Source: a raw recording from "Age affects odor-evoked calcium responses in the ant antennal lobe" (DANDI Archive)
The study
The authors image odour-evoked calcium signals in the antennal lobe of living clonal raider ants (Ooceraea biroi), comparing ants about two weeks old (nurse-like) with ants about two months old (forager-like), using five general odorants and two alarm pheromones at 3% or 48%.

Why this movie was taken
It is one of many recordings in that comparison, not picked for its content. A 20-day-old worker from the young group (line B; ie1-DsRed, ObirOrco-QF2, 15xQUAS-GCaMP6s) is given 48% propionic acid, a general odorant, triggered from 2.4 to 7.4 s. GCaMP6s reports calcium in Orco-positive olfactory sensory axons in the glomeruli. Two-photon, right antennal lobe; up is lateral, right is anterior. Top row: mean of 4 planes 25-70 µm deep; bottom row: mean of 4 planes 85-130 µm deep. Left: fluorescence, contrast set separately for each row. Right: dF/F against the first 3 volumes (dark grey no change, brighter a rise, black a fall of 25% or more). 40 volumes, 1.21 s apart, 0-47.18 s; 0.385 µm per pixel. Only 8 of 33 planes are used, so some glomeruli are missed. Planes were aligned in x and y only: depth shifts can cause flicker or lobe-wide bright and dark mottling, and bleaching slow dimming.

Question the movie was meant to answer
Does calcium in the antennal lobe change around the odour stimulus and, if so, where, when and for how long?

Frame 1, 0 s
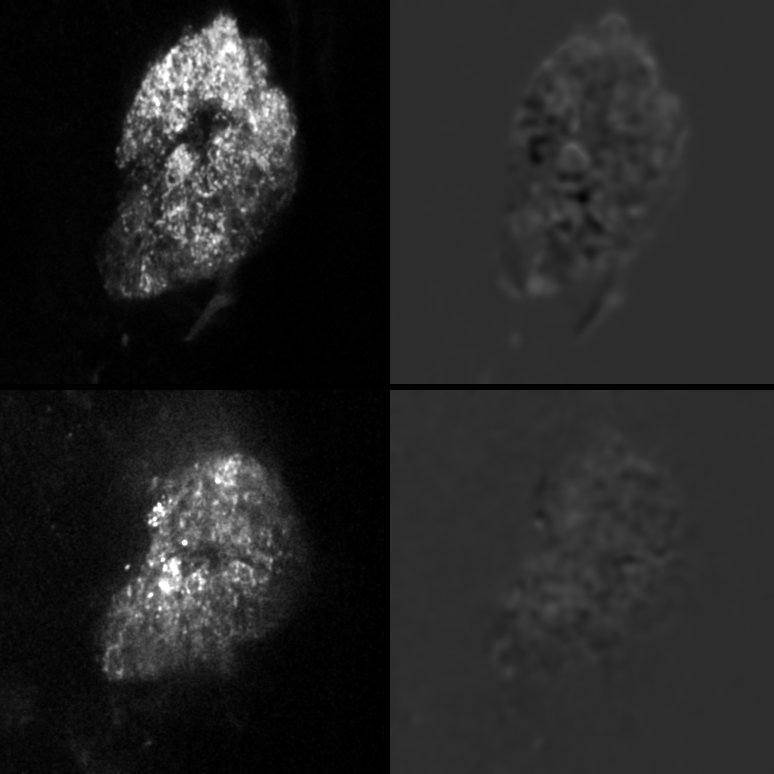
This antennal lobe is the ant's first olfactory relay, where axons of sensory neurons from the antenna end in glomeruli. In ants generally, neurons sharing a receptor converge on the same glomerulus, so an odour becomes a spatial pattern of active glomeruli, shaped by local interneurons and passed on by projection neurons. Clonal raider ants have roughly 500 glomeruli, most supplied by Orco-dependent neurons. Here GCaMP6s sits in those Orco-positive axons, so it reports sensory input: spikes open calcium channels in the terminals, and brightness rises. Propionic acid tests which of these inputs a strong, general odorant recruits. In other insects, small acids are sensed largely by ionotropic receptors that do not need Orco, so the visible response could be sparse.

At 0 s, before the odour, the lobe is at rest. Resting GCaMP fluorescence outlines granular, densely packed axon terminals around a dim centre in the superficial planes, probably a glomerulus-poor core of fibres. Deeper terminals are patchier, with bright clusters toward the posterior edge. No glomerulus stands out as clearly active; the fine light and dark mottling, strongest superficially, is measured against a baseline that includes this volume and more likely reflects slight tissue movement than odour-driven calcium.

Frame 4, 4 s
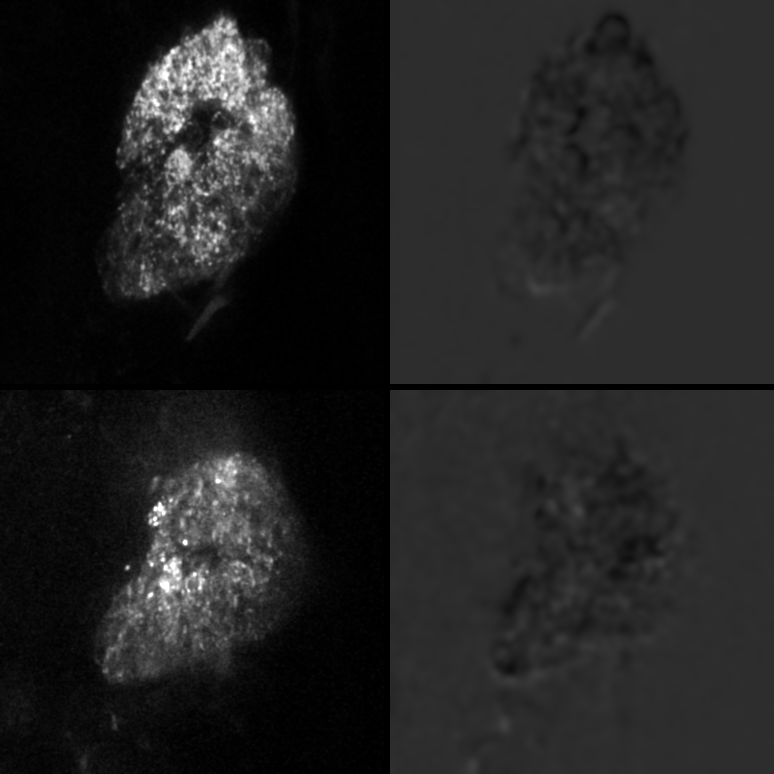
The Orco-positive axons show no odour response yet, although the propionic acid trigger came about 1.2 s before this volume. No glomerulus-sized patch brightens at either depth, and the terminals keep their resting granular pattern. This silence says little about which inputs the acid recruits, because the odour has probably not reached the antenna: in another recording from this same ant, 3-hexanone on the same trigger schedule also evokes nothing at 3.6 s and first raises terminal calcium at 4.8 s. GCaMP6s itself would report strong firing within a few hundred milliseconds.

The terminals look slightly dimmer across much of the lobe, with darker patches in the anterior deep planes and along the deep posterior-medial edge. This drop began before the trigger: both depths had already lost 5-7% of their signal by the second volume and are now 8-10% below the first. It therefore cannot be odour suppressing spontaneous firing, and early bleaching or settling of the tissue is likelier. A dark rim at the lateral tip and thin bright lines at the medial border also point to slight movement.

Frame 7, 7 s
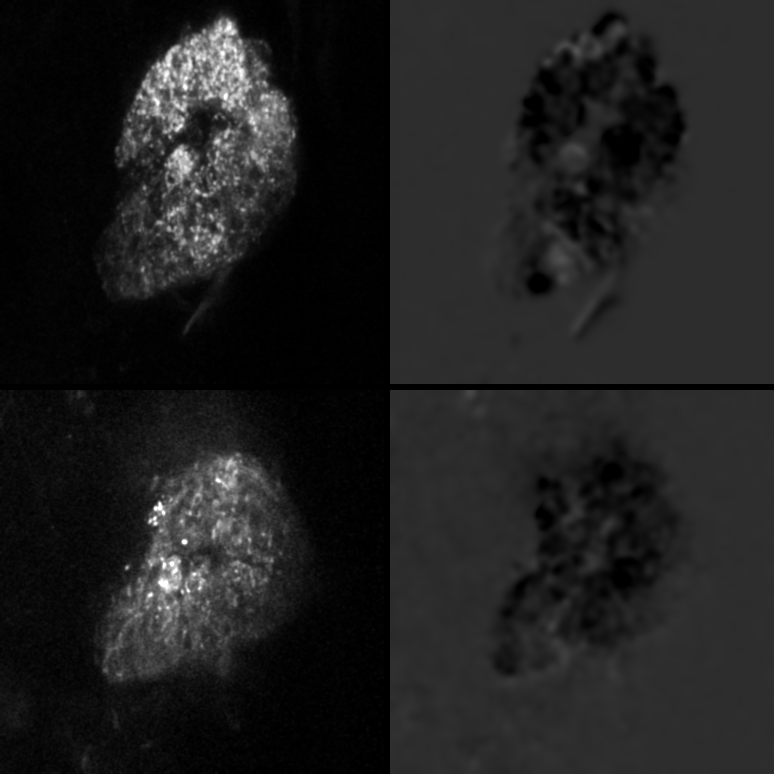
During the odour pulse, calcium-reporter signal in the Orco-positive axons falls modestly through much of the lobe, with no strong glomerular rise. The mean drop at 7 s is about 14% at both depths, and losses of 25% or more, beside the core and along the lateral and anterior margins, cover only about a tenth of the superficial lobe and less of the deep planes. One rounded, glomerulus-sized spot at the superficial posterior-medial end darkens most, but it had already flickered dark at 2 s, before odour could arrive, and recovered at 4 s, so it is a poor guide to inhibition. The bright glomerulus just posterior to the core holds its level.

Beside the dark spot, a small posterior-medial patch brightens at 5-6 s, reaching about 30% above rest by 6 s and staying near that at 7 s. This is when odour should be arriving, so the patch is a candidate for weak odour-driven calcium entry, although its rise next to a darkening neighbour could also mean tissue sliding through focus.

The general loss could mean that propionic acid suppresses spontaneous firing in many sensory neurons, or that GABA-releasing interneurons reduce calcium entry at their terminals; strong acid might also quench GCaMP by lowering pH. A depth shift competes seriously: the deep terminals now look more streaky, and the medial fibre has paired light and dark edges. Recovery after odour offset will help test these.

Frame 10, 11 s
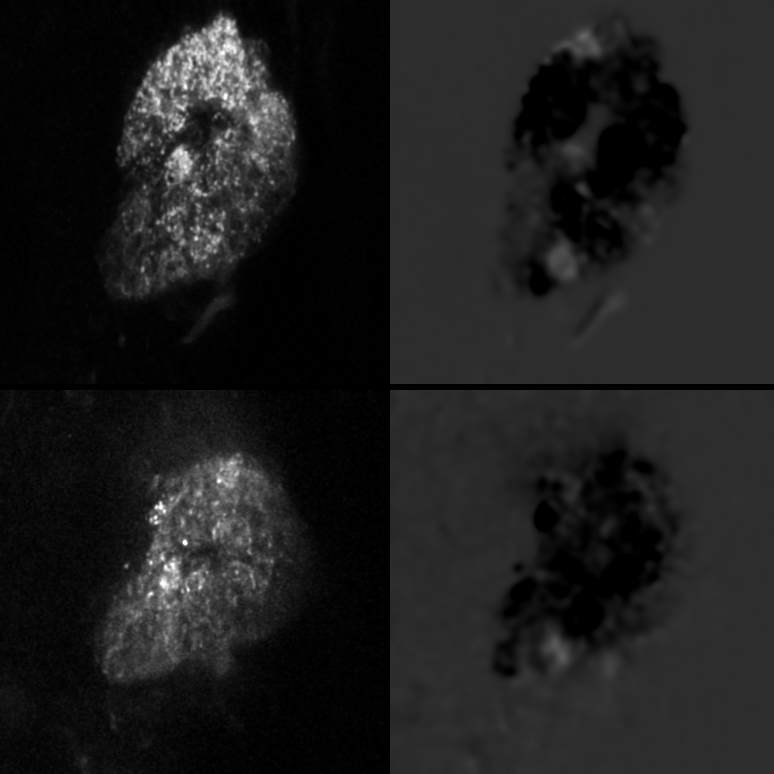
The Orco-positive axons keep losing calcium-reporter signal after the odour trigger ends at 7.4 s. After a brief superficial pause at 8 s, the dark patches deepen and merge on both sides of the core and through the deep anterior and central terminals; by 11 s losses of 25% or more cover nearly half the superficial lobe and almost a third of the deep lobe. A suppression that ended promptly with the trigger should be recovering by now. Lingering propionic acid, slow interneuron inhibition or acidification could prolong the loss, but progressive depth drift could too, especially as the medial fibre has changed shape. Bleaching alone would not spare neighbouring patches.

Against this fall, the small posterior-medial group of terminals that began to brighten during the pulse strengthens. Its superficial patch is a compact, glomerulus-sized spot by 10 s, about 60% above rest, then drops to roughly half that at 11 s; a weaker deep patch beneath it emerges at 10-11 s. An onset close to odour arrival makes this the best candidate so far for odour-driven calcium entry, perhaps in stacked glomeruli. The sudden drop at 11 s and the growth after offset mean that tissue moving in and out of focus remains possible.

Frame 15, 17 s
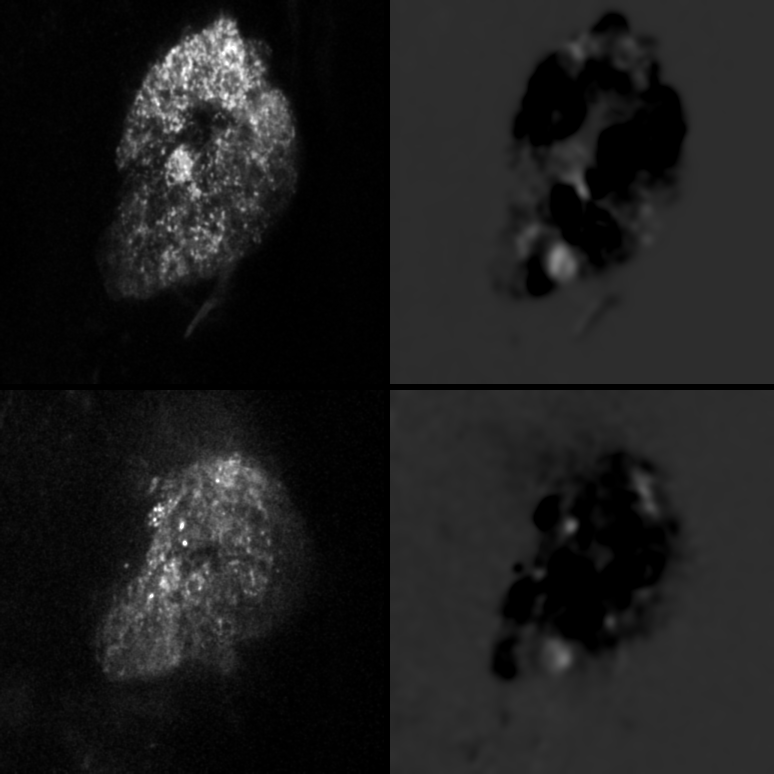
The Orco-positive axons have not recovered: almost 10 s after the trigger ended, the losses beside the core, along the anterior margin and through most of the deep terminals persist. The fall levels off at about 13 s, with the lobe about a quarter below rest and losses of 25% or more over more than half of it at both depths. Dark and bright areas now keep a fairly fixed map, as expected if much of the tissue has settled at a slightly different depth. Lasting acidification or inhibition by lingering acid remains possible, but a brief odour-locked suppression fits poorly.

The superficial posterior-medial spot stays weak or narrow at 12-13 s, then brightens to about 90% above rest by 17 s, well beyond its 10 s level and long after offset. The deep patch beneath disappears at 12 s and returns unevenly. GCaMP6s signals usually decay too slowly for such flicker to suit calcium alone. A dark lateral cap, a deep anterior-lateral streak and, by 17 s, a sub-glomerular bright dot also favour movement through focus. The superficial spot remains a tentative candidate for calcium entry.

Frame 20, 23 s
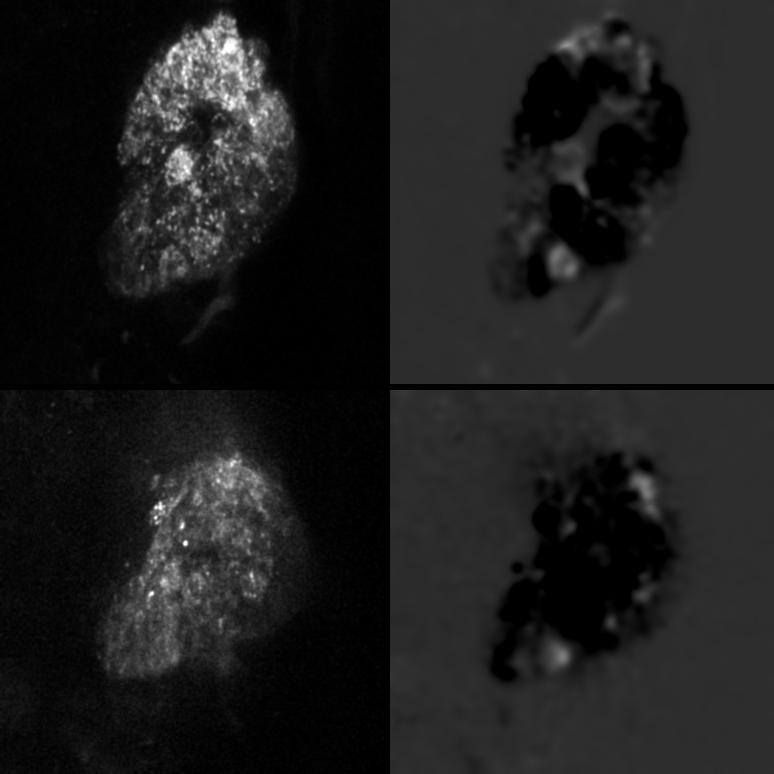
The Orco-positive axons still do not return to their pre-odour state: almost 16 s after the trigger ended, the calcium-reporter losses beside the core and through the deep terminals keep nearly the same map. Only the anterior superficial loss loosens, splitting into two patches by 23 s. A loss this stable is hard to explain as brief suppression of firing. A lasting change of depth fits better, though prolonged acidification or inhibition cannot be excluded.

The superficial posterior-medial spot peaks at 19-21 s, roughly doubling its resting signal, then drops to about half that rise at 22-23 s within one volume. Late calcium entry could produce the slow climb, but the abrupt step down suits displacement better. Its deep counterpart dips at 21 s and is back at 22 s, so it is less convincing.

At 22-23 s, the posterior-lateral rim near the tip brightens as the dark cap shrinks, and the deep anterior-lateral streak strengthens. The medial fibre changes shape at the same time, so the tissue has probably shifted again rather than these terminals joining a delayed odour response.

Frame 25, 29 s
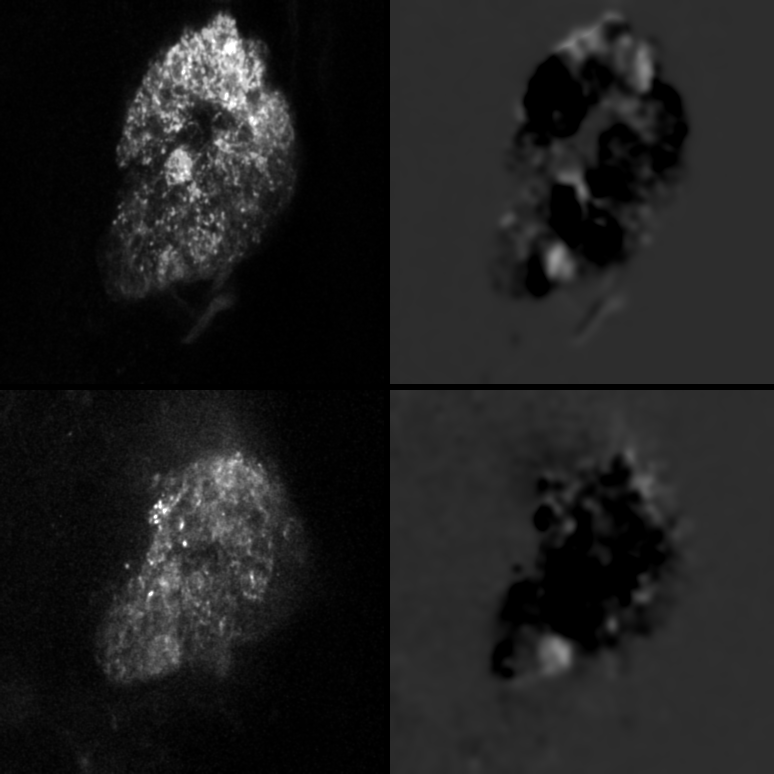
The Orco-positive axons show no new odour-locked response, but the broad loss of calcium-reporter signal begins to ease about 20 s after the trigger ended. Losses of 25% or more now cover about two-fifths of the superficial lobe, down from more than half at 23 s, and the deep loss shrinks from about three-fifths to under half. This is partial recovery, mainly at the anterior margin and beside the core; fading inhibition or acidification could cause it, but so could tissue moving back toward its earlier depth.

Two deep bright areas now trade places. The posterior-medial patch is strong at 24 s, weak at 25-27 s and strong again at 28-29 s, while the anterior-lateral streak peaks at 25-27 s and fades as the patch returns. Opposed inputs could do this in principle, but such repeated exchange across the lobe, with the medial fibre changing shape too, fits tissue rocking in depth much better. A superficial anterior-lateral patch also stands out more as the deep streak fades, as if tissue were shifting between depth ranges. The deep patch is therefore poor evidence for calcium entry.

The superficial posterior-medial spot persists but swings between about 50% and 95% above rest, weakest at 27 s and full again at 29 s. It outlasts the deep exchanges, yet so unsteady a course still cannot be tied securely to propionic acid.

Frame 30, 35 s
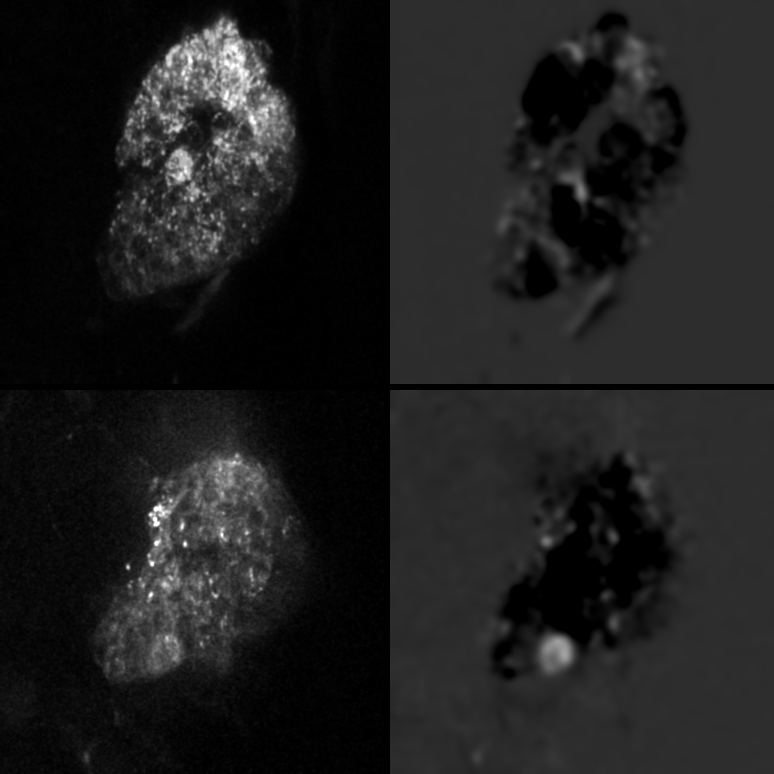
The superficial posterior-medial terminals now lose the spot I had kept as the best candidate for calcium entry. It holds through 33 s, is still clear at 34 s and is gone by 35 s, replaced by a faint streak beside its dark neighbour. In that same volume the deep patch directly beneath it, weaker and spread at 34 s, becomes a bright, round glomerulus-sized disc, and the resting signal there shows a clearer round outline.

Two stacked glomeruli could switch oppositely, but a single glomerulus sliding between depth ranges is likelier. The dark cap at the lateral tip returns, the deep anterior-lateral streak fades and the medial fibre changes shape over the same seconds. So my earlier point that the spot outlasts these swings no longer holds. A real rise in this glomerulus is not excluded, but it cannot be separated from movement.

Elsewhere, the partial easing of the broad signal loss stalls: almost 28 s after offset, losses of 25% or more still cover about two-fifths of both depths, so the axons have not returned to their pre-odour level.

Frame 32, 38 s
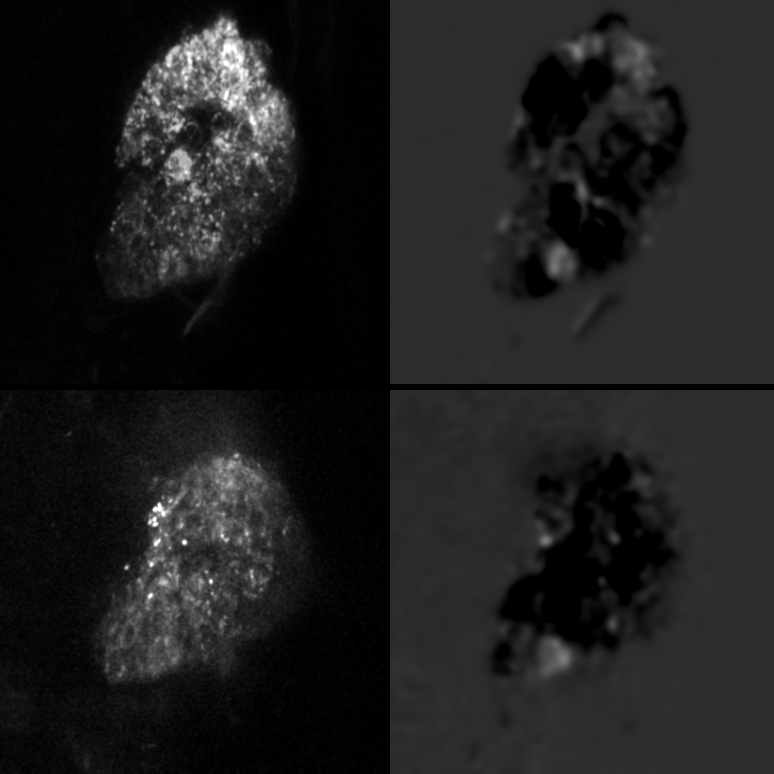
The superficial posterior-medial terminals regain their bright spot at 36 s and keep it at 38 s, so its loss at 35 s was a one-volume dropout. GCaMP6s usually decays too slowly for a sustained calcium rise to vanish and return this fast, so brief displacement from the superficial planes is likelier. The dark cap at the lateral tip shrinks at 36 s and returns at 38 s, and the medial fibre changes shape again, which supports movement.

The deep disc stays bright at 36 s, then becomes weaker and less round by 38 s as its resting outline fades. Because both patches are bright together, the simple exchange I favoured at 35 s is incomplete: one glomerulus may span the depth gap, or two may be stacked. A slow calcium rise beneath this movement remains possible, but is not tied to propionic acid.

Elsewhere, the Orco-positive axons keep their broad signal loss 30 s after offset.

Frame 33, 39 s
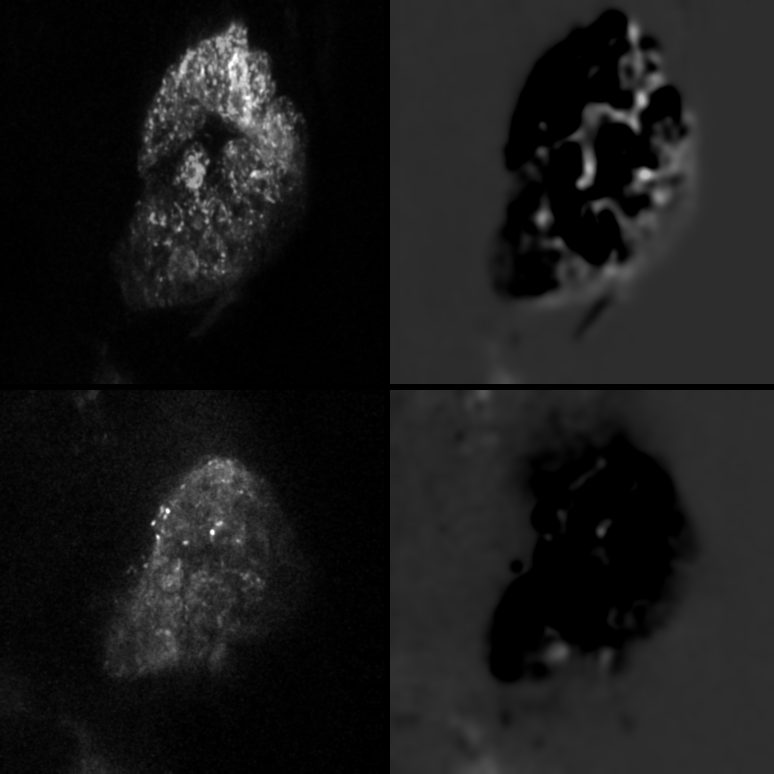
The whole antennal lobe moves abruptly between 38 and 39 s, so this is mechanical displacement of the brain rather than a wave of calcium change. The superficial Orco-positive terminals sit about 4 µm further medial and 3-4 µm further anterior even after x-y alignment, and present a different cross-section: the dim core looks longer, a cleft separates the lateral terminals from those below, the bright glomerulus behind the core is narrower, and rounded glomerular outlines appear near the medial edge. The medial fibre dims and blurs, most of the deep bright clusters vanish although the deep outline hardly shifts sideways, which suggests movement in depth, and faint tissue appears beyond the lobe posteromedially. Firing cannot rearrange anatomy like this. The living ant probably moved its head or gut muscles, or a haemolymph pressure pulse pushed the brain.

The near-complete deep loss and the thin bright ridges around the core therefore compare mismatched tissue, and cannot be read as inhibition or activation. The superficial posterior-medial spot is gone and its deep counterpart shrinks to a remnant; neither can be judged as calcium in this volume.

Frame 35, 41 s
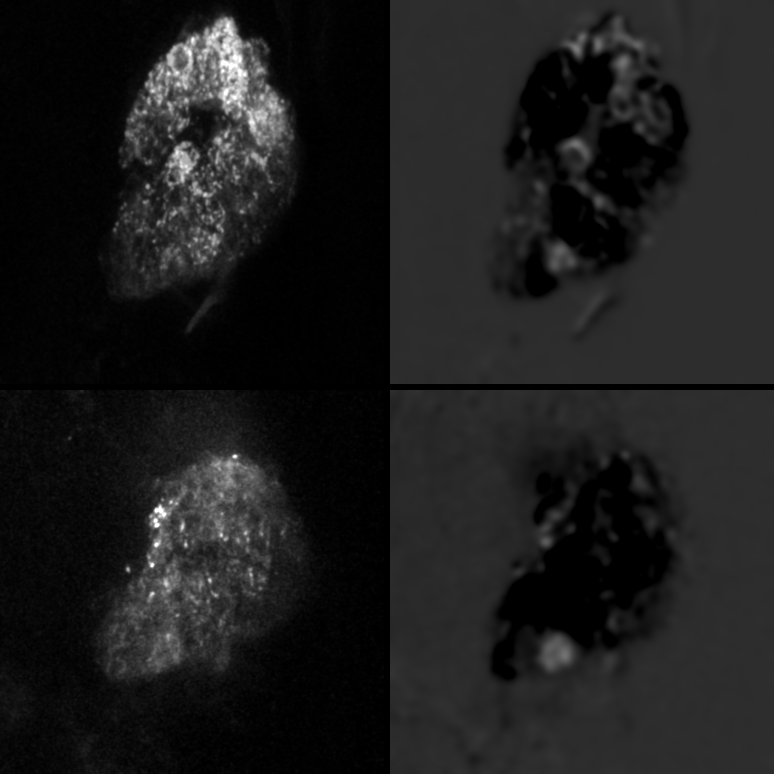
The antennal lobe springs back toward its earlier position after staying displaced through 39-40 s, so this was a brief, largely reversible push on the brain. By 41 s the superficial Orco-positive terminals surround a short, dim core again, the lateral cleft has closed, the medial fibre is sharp, and the deep bright cluster at the posterior-lateral edge has refilled. A relaxing muscle contraction or pressure pulse probably explains the return; recovering calcium could not restore anatomy.

The return is incomplete. A bright ring now surrounds the glomerulus behind the core, as expected from a wider section through it, and another round outline stands out near the lateral tip, where the dark cap has gone.

The posterior-medial superficial spot and deep disc both reappear with the tissue. They therefore mark a real local structure, either raised in calcium or simply cut at a brighter depth. Losses beside the core and in deep terminals also persist, still without identifiable odour timing.

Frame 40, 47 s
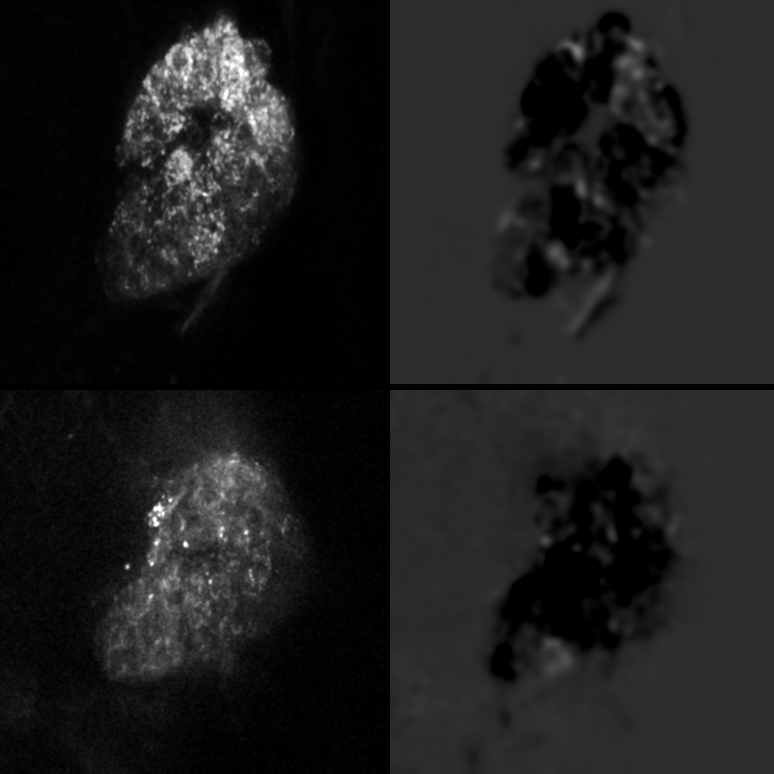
The antennal lobe settles after the push, but its Orco-positive axons do not return to their pre-odour state. The bright ring around the glomerulus behind the core is gone by 44 s and the dark cap at the lateral tip returns, so the ring probably came from an altered section through that glomerulus, not lasting calcium entry.

The deep posterior-medial disc is brightest at 42 s, holds at a somewhat lower level through 46 s and drops to a faint remnant only in the last volume. The superficial spot above it instead shrinks at 42 s, recovers by 45 s and narrows again. Neither course is a smooth calcium decay, and the mismatch, with the medial fibre still changing shape, favours tissue sliding through focus.

The broad signal losses persist almost 40 s after offset, covering about half the lobe. In these planes, then, propionic acid evokes no secure odour-locked rise. The axons and reporter work: in another recording from this ant, 3-hexanone raises calcium across nearly all the deep terminals within seconds. Weak recruitment by the acid is compatible with acid sensing outside the Orco pathway, as in mosquitoes, where Ir8a serves carboxylic acids (PMC12193925), but movement could hide weak activation or suppression, and unsampled glomeruli may have responded.

